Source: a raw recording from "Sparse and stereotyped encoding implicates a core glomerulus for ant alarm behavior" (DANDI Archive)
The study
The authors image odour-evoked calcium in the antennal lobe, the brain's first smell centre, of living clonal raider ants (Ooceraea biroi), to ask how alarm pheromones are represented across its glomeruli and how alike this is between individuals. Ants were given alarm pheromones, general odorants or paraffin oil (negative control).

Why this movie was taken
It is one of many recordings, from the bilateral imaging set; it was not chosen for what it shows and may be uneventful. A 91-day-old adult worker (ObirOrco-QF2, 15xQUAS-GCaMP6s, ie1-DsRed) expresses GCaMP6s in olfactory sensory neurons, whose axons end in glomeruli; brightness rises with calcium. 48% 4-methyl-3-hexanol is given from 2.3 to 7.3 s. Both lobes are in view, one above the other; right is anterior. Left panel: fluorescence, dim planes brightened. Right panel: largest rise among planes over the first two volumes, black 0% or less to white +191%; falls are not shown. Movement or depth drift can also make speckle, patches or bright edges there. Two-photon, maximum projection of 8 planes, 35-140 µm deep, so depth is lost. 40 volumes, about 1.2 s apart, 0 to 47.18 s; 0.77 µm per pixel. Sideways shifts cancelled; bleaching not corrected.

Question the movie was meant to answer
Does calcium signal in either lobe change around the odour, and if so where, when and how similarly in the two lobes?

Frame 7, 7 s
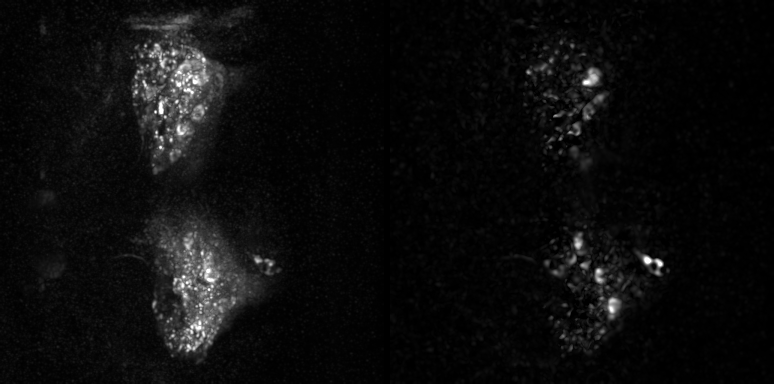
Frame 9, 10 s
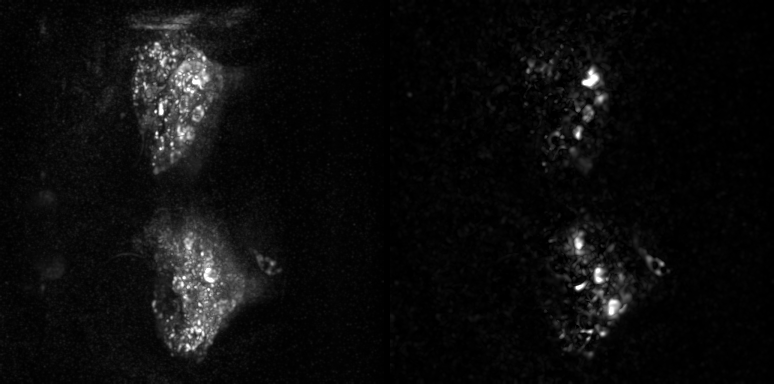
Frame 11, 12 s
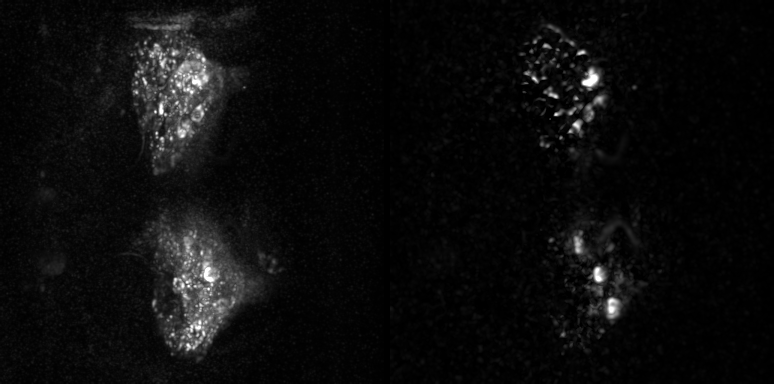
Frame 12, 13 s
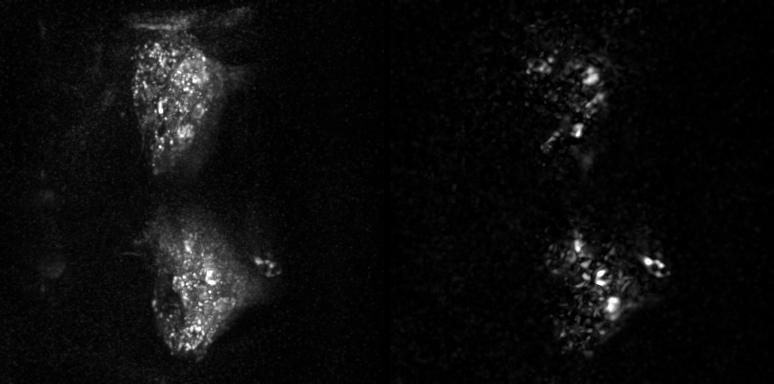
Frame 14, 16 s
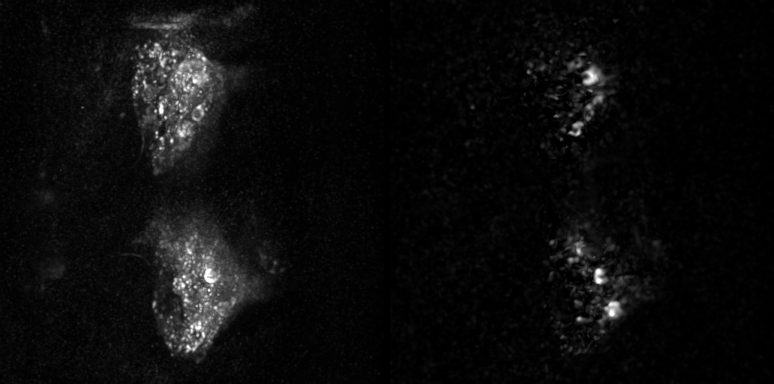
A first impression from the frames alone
Neighbouring glomeruli clear calcium in sequence, and the middle one lasts far longer. Seen: all three glomeruli are recruited at about 6-7 s. The midline-facing one weakens at 15-16 s and the strong anterior one from 17 s. The middle one stays near its maximum through 17 s, is still the clearest patch at 25-31 s and remains faintly visible near 45 s. Inference: the three share an odour pulse and an indicator, so the order probably reflects receptor-neuron differences such as a higher-affinity receptor that still detects residual odour, less adaptation, or different presynaptic inhibition. If so, the identity of the active set encodes time since exposure, which could let an ant tell fresh alarm from fading alarm. Depth drift and uncorrected bleaching could distort the individual rates.

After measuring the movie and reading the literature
One smell-centre unit stays active longer than neighbours
After a five-second puff of alarm scent, one unit in one lobe of a single ant's smell centre stayed bright about five to seven seconds longer than its strongest neighbour in two of two trials, but the opposite lobe and three other ants did not show the same spatial order.

The decisive test, motion-corrected traces from single planes, cannot be run on these projections, and one available check went against the finding. The claim kept is narrow: in 2 of 2 odour trials of one ant, in one lobe, the middle of three glomeruli stayed bright longest in the dF/F panel.

After a 5 s puff of 4-methyl-3-hexanol all three rose together at 6-7 s. Using only pixels that never reached the display ceiling, half-peak came at 19.4 s (midline-facing), 21.8 s (anterior) and 26.6 s (middle). The same ant's second trial gave 20.6, 23.0 and 30.2 s. The middle one is reliably last in this panel (bootstrap P 0.987 and 0.999, frames within a trial); the order of the other two is weaker (0.95 and 0.91). Paraffin oil evoked nothing in the three.

Two statements of the first reader need correction. The middle glomerulus is not visible near 45 s. And in the main movie it mainly starts to fall later, holding 90% of peak to 18 s against 12-14 s, then falling at nearly its neighbours' rate (8.0, 7.6 and 7.0 s between fixed levels); in the noisier repeat its tail is slower too.

Could processing make this? Clipping alone does not, and the order survives in well-registered frames. But the right panel takes the largest rise among eight planes, so another plane or a focus shift could prop up the signal. In the fluorescence panel, unclipped rim pixels show no reliable delay (P 0.54 and 0.28), while the whole patch is late but 12% saturated. I therefore put the reality of the delay at 0.75.

The cause is untested. Slowly clearing odour combined with differing sensitivity is the leading inference; slower adaptation or calcium clearance fits nearly as well. Comparing rise with fall was inconclusive because planes are sampled at different times.

A general rule is not supported. By position, the middle glomeruli of the opposite lobe are not slower in the repeat, and 0 of 3 other ants show a clear middle-slowest order; one shows the reverse (27.3 s anterior, 16.4 s middle). Identities were not matched, so a receptor-specific property is neither shown nor refuted.

Glomerulus-specific speed of sensory-axon calcium is known in Drosophila (PMC6581506; PMC5960692). The same laboratory's ageing study plots alarm-glomerulus time courses (PMC11265976). The source paper could not be opened. What is left as new is one more example, in one ant. That ants read elapsed time from the active set remains speculation.

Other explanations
1. Slower intrinsic kinetics of B (adaptation, calcium clearance, unbinding, presynaptic inhibition). For: B lags C on the rise as well as the fall in the main movie, and the tail is slower in the repeat. Against: a 1.2 s plane-timing shift removes the rise lag in the repeat; level-matched fall is near equal in the main movie. About 0.3.

2. Indicator saturation or dF/F compression. For: flat top, brightest left-panel baseline (0.46 against 0.17-0.26; depth brightening confounds this). Against: B's peak is no larger than C's, and never-clipped dF/F pixels keep the delay. About 0.15.

3. Projection, motion or depth drift. The right panel takes the largest dF/F among 8 planes, so a structure in another plane or a focus shift can prop up the value, and falls are hidden; this could produce part of the delay and may explain why the left-panel rim disagrees. For: strong speckle in frames 13, 16-20, 28, 30-32 and left-right panel disagreement. Against: same place in both trials, smooth trace returning to near baseline in the main movie, order holds in well-registered frames; the 1 paraffin trial shows no such patch. About 0.2.

4. Display clipping. Not sufficient in dF/F: 26.9 s unclipped, 27.3 s all pixels. It does compromise the left-panel whole-patch trace.

5. Bleaching. Would lower traces, not prolong one; left-panel loss in paraffin is 5-8% in B and C.

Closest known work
PMC6581506 (opened in passages), nearest. Drosophila ORN axon calcium has glomerulus-specific kinetics (VM5d slower than DM1, with GCaMP3 and GCaMP6f), and DM4 saturates at high concentration. Same: neighbouring sensory glomeruli differ in speed under one odour. Differs: fly, flickering stimulus.

PMC5960692 (opened in passages). Drosophila ORN axons show on, off and prolonged glomerular responses; post-odour patterns differ from odour patterns but are not predictive of odour identity. Differs: stimulus checked by photoionisation detector, with suction of residual odour.

PMC11265976 (opened in passages). Same ant, indicator, odours and pulse; one temporal finding, PGb responses to 3-hexanone decline more slowly in old than young ants. Differs: an age effect in one glomerulus, not an order among neighbours.

PMC11449909 (abstract only). Stimulus-duration coding in moth ORNs.

Left as new: only that a similar glomerulus-to-glomerulus difference is seen for an alarm pheromone in 1 ant.

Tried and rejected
- Left panel as independent confirmation: failed. Unclipped rim pixels show no reliable delay (P(B>C) 0.54 and 0.28); the whole patch does but is 12% saturated.
- Clipping as sole cause in dF/F: rejected.
- Motion as sole cause: order kept in well-registered frames, but projection effects are not excluded.
- Single-exponential tau over 14-36 s: misleading because it spans B's plateau.
- Rise-against-fall hysteresis to separate static affinity from slow kinetics: inconclusive because of plane timing.
- Same positional order in the opposite lobe: not found.
- Slow patch in 15992397 at (154,204), half-decay 37 s: does not return to baseline (0.45 at 44-47 s), so drift is possible; not counted.
- B visible at 45 s: not supported.
- Cannot be run here: single-plane 3D-corrected traces, odour measurement, dose series in this ant.
- The paraffin part of a check crashed on one region; the dF/F values come from a check.

